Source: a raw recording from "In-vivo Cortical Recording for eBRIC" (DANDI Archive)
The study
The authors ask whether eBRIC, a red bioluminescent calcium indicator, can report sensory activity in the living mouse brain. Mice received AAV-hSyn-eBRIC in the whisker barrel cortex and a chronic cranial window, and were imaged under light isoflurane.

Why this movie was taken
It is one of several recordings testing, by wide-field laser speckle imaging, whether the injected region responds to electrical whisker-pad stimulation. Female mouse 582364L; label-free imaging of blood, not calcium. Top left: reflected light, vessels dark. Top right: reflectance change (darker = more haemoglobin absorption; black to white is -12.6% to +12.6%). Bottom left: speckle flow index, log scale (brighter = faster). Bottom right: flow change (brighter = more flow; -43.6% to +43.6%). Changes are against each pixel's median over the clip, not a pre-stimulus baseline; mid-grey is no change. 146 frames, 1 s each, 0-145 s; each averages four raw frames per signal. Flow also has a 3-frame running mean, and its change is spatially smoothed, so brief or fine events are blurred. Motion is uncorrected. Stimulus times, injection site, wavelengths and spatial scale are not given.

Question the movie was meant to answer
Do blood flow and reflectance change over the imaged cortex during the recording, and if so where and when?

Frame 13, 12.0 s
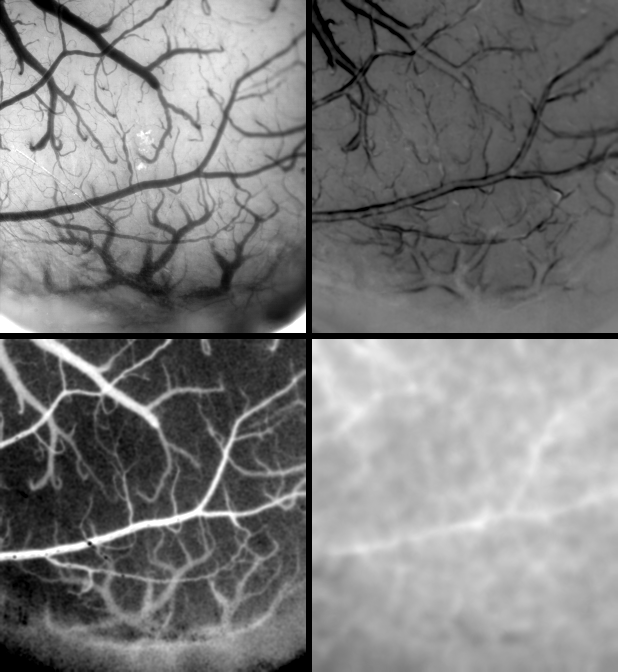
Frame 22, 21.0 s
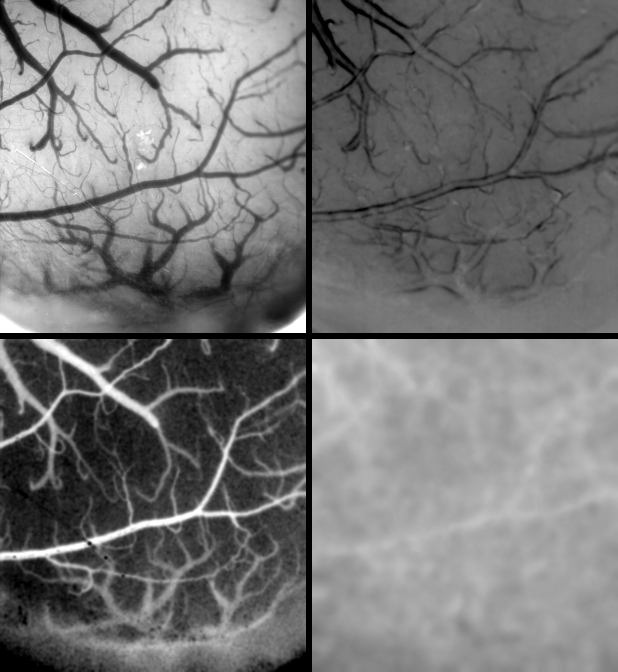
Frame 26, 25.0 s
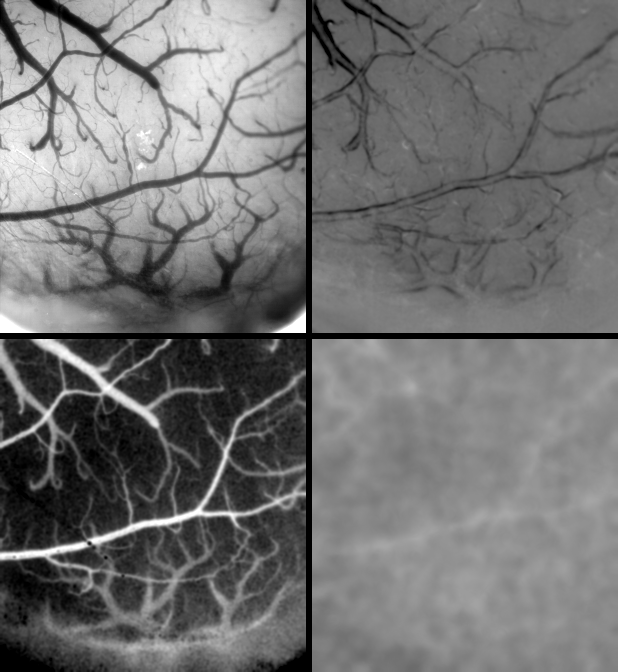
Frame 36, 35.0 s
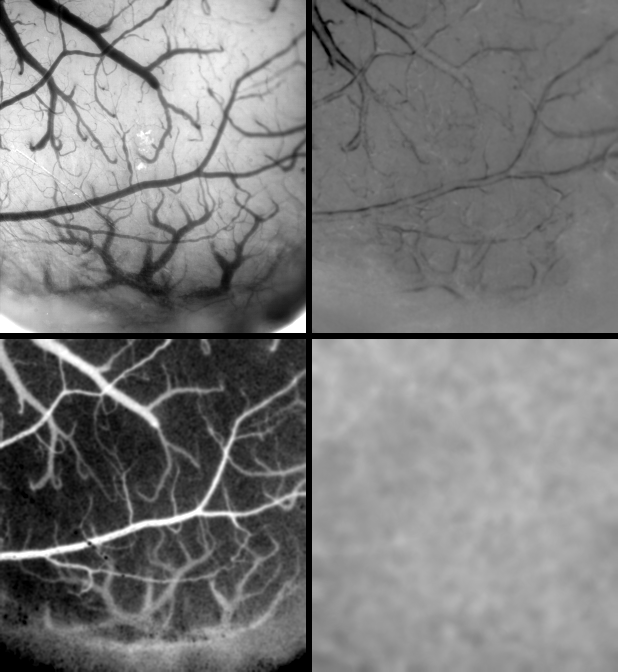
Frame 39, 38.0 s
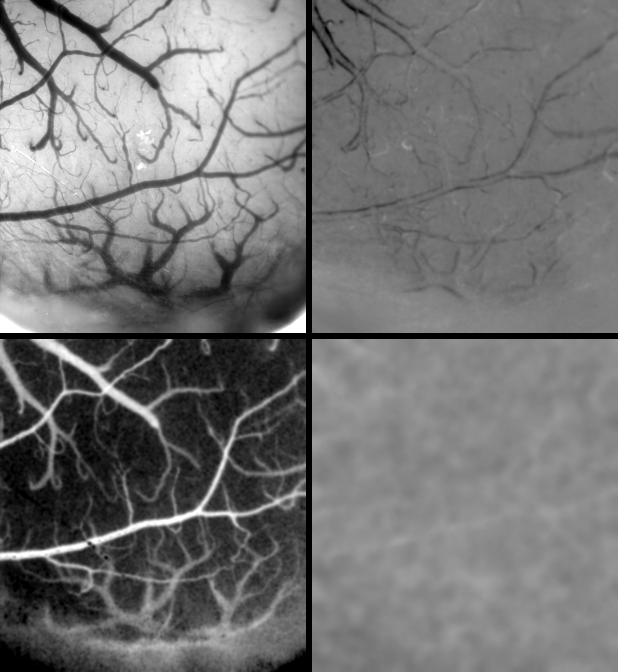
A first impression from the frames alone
One side of the cortex repeatedly surges more than the rest. Seen: flow gains are larger there at 12-14 s, at 43 s (about 19 points versus 9-11 elsewhere, per the notes), at 65 s and at 95 s, and tissue there darkens with the rise at 14, 43 and 95 s. The side also leads the recovery at 102 s. Inference: this could be whisker cortex responding, spontaneous regional activity, or a separate arterial territory with greater gain to a shared drive. The area is broad and runs off the window, so it is not a proven barrel response.

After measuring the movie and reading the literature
Left cortex surges alone, but right does too
In one anaesthetised mouse, the left part of the viewed brain surface sometimes gains blood and flow while the right does not, but the right does the same less often, and nothing recorded shows whether whisker stimulation, spontaneous activity or vessel behaviour is the cause.

What would decide the cause could not be tested: stimulus times are not stored, no unstimulated recording or second mouse was available, and no barrel or expression map accompanies the files. A test I could run came out against the strong claim. Applying the same event rule to the right side finds regional events there too: 9 of 23 are strictly independent, against 15 of 26 on the left over three recordings of one mouse. In this movie it is 5 of 12 left and 3 of 10 right.

What remains is narrower and real. The imaged cortex mostly rises and falls together; one field-wide time course explains 85%, 88% and 68% of fast flow variance. On top of that, the upper-left tissue sometimes surges alone. At 11-14 s its flow rises 8.5 points while the right stays flat; at 60-66 s 7.5 against 0.6; at 91-95 s 4.3 against -1.4, each with stronger darkening. Flow and reflectance, taken under different illuminations, agree after the shared signal is removed (r -0.71, -0.57, -0.89). The 43 s event is mainly a shared surge. The left wins only 4 of 10 shared rises here, and its lead near 100 s is one event. The left dominates clearly only in rec_16170769, where 8 of 8 left events are independent.

Could processing make it? Averaging to 1 s, the 3-frame mean and the median baseline blur or offset events but act alike on both sides, so they cannot create a one-sided rise seen in two signals (inference). Clipping is absent at 11-13 s and 8% at 14 s. Subtracting the shared signal can exaggerate opposite-sided events, so raw rises were required too. Motion is tiny, though residual flow correlates with one motion axis in two movies.

The pattern appears to move with tissue: reflectance profiles match best at 46-48 px, the displacement between recordings. My earlier evidence from a fixed edge failed a fairer test and is withdrawn.

Local neural activity is a likely but untested cause, spontaneous or evoked. The paper reports that whisker-pad stimulation changed flow, but events are irregular (p 0.17-0.32) and unaligned between recordings. An arterial or vasomotor territory remains a strong rival. The closest opened paper, PMC4922613, already describes global plus local haemodynamics in mouse cortex; only this instance is left as new.

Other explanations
1. Arterial or vasomotor territory, or a slow spatial gradient, without local neural drive (about 30%). For: the right has comparable independent events (9 of 23), the residual component is a smooth left-right gradient, and the patch edge runs near large vessels in some events. Against: flow excess crosses the main horizontal vessel at 11-14 s.

2. Gain difference only. Rejected as sufficient. Gain is higher on the left (flow 1.12 / 1.19 / 1.51; reflectance 1.41 / 1.59 / 1.43), and shared signal explains 85 / 88 / 68% of fast flow variance, but it cannot make the left rise while the right is flat.

3. Motion, illumination or processing artefact (about 5%). Motion is at or below 0.2 px. Against me: residual flow correlates with one motion axis in main (-0.59) and rec_16170770 (-0.37), though not in rec_16170769 (-0.08), where the effect is largest. Residual traces depend on the chosen regions and on subtracting a shared signal, which can by itself create opposite-sign left and right 'events'; raw regional rises were therefore also required.

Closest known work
Nearest: PMC4922613 (opened): awake mouse visual cortex, haemodynamics split into a large global component plus a local stimulus-driven one. Same: global plus local structure. Differs: awake, visual cortex, known stimulus. Left as new: only an instance in an anaesthetised, window-implanted mouse, with flow and reflectance together.

PMC3488699 (opened): anaesthetised rodent barrel cortex, electrical whisker-pad stimulation; responses superpose on ongoing fluctuations. Differs: known stimulus times, total haemoglobin.

PMC8504408 (opened): burst-coupled flow rises under deep isoflurane, rat, single-point laser Doppler.

PMC7495356 (abstract only): whisker-evoked haemodynamics in mouse barrel cortex.

PMC12361817 (abstract only): laser speckle vasomotion in awake mouse brain.

PMC10153266 (opened by keyword; preprint of the paper's cited speckle method): the keywords matched only one reference, nothing on whisker or spontaneous events.

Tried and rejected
- My earlier fixed-edge argument (edge at 102-123 px in tissue coordinates) is withdrawn: its windows were set in tissue coordinates, which favours that answer. With windows set in camera coordinates the rec_16170769 edge falls at tissue x 70-90 against 110-118 in the others, and the steepest point of single events scatters from 11 to 141. A check, using tissue-set windows, also gave medians of 103-111. Only the profile-shape match is kept.
- Map similarity r 0.74 among left events vs 0.10 with other rises: events were chosen by eye as left-sided, so partly circular. Unregistered maps often correlate nearly as well.
- Residual component maps for camera vs tissue locking: uninformative.
- Pure gain account: insufficient.
- Regular stimulus schedule and shared schedule across movies: not found; low power in clips of 107-146 s.
- Consistent left-to-right propagation: lag under 0.2 s with 1 s frames.

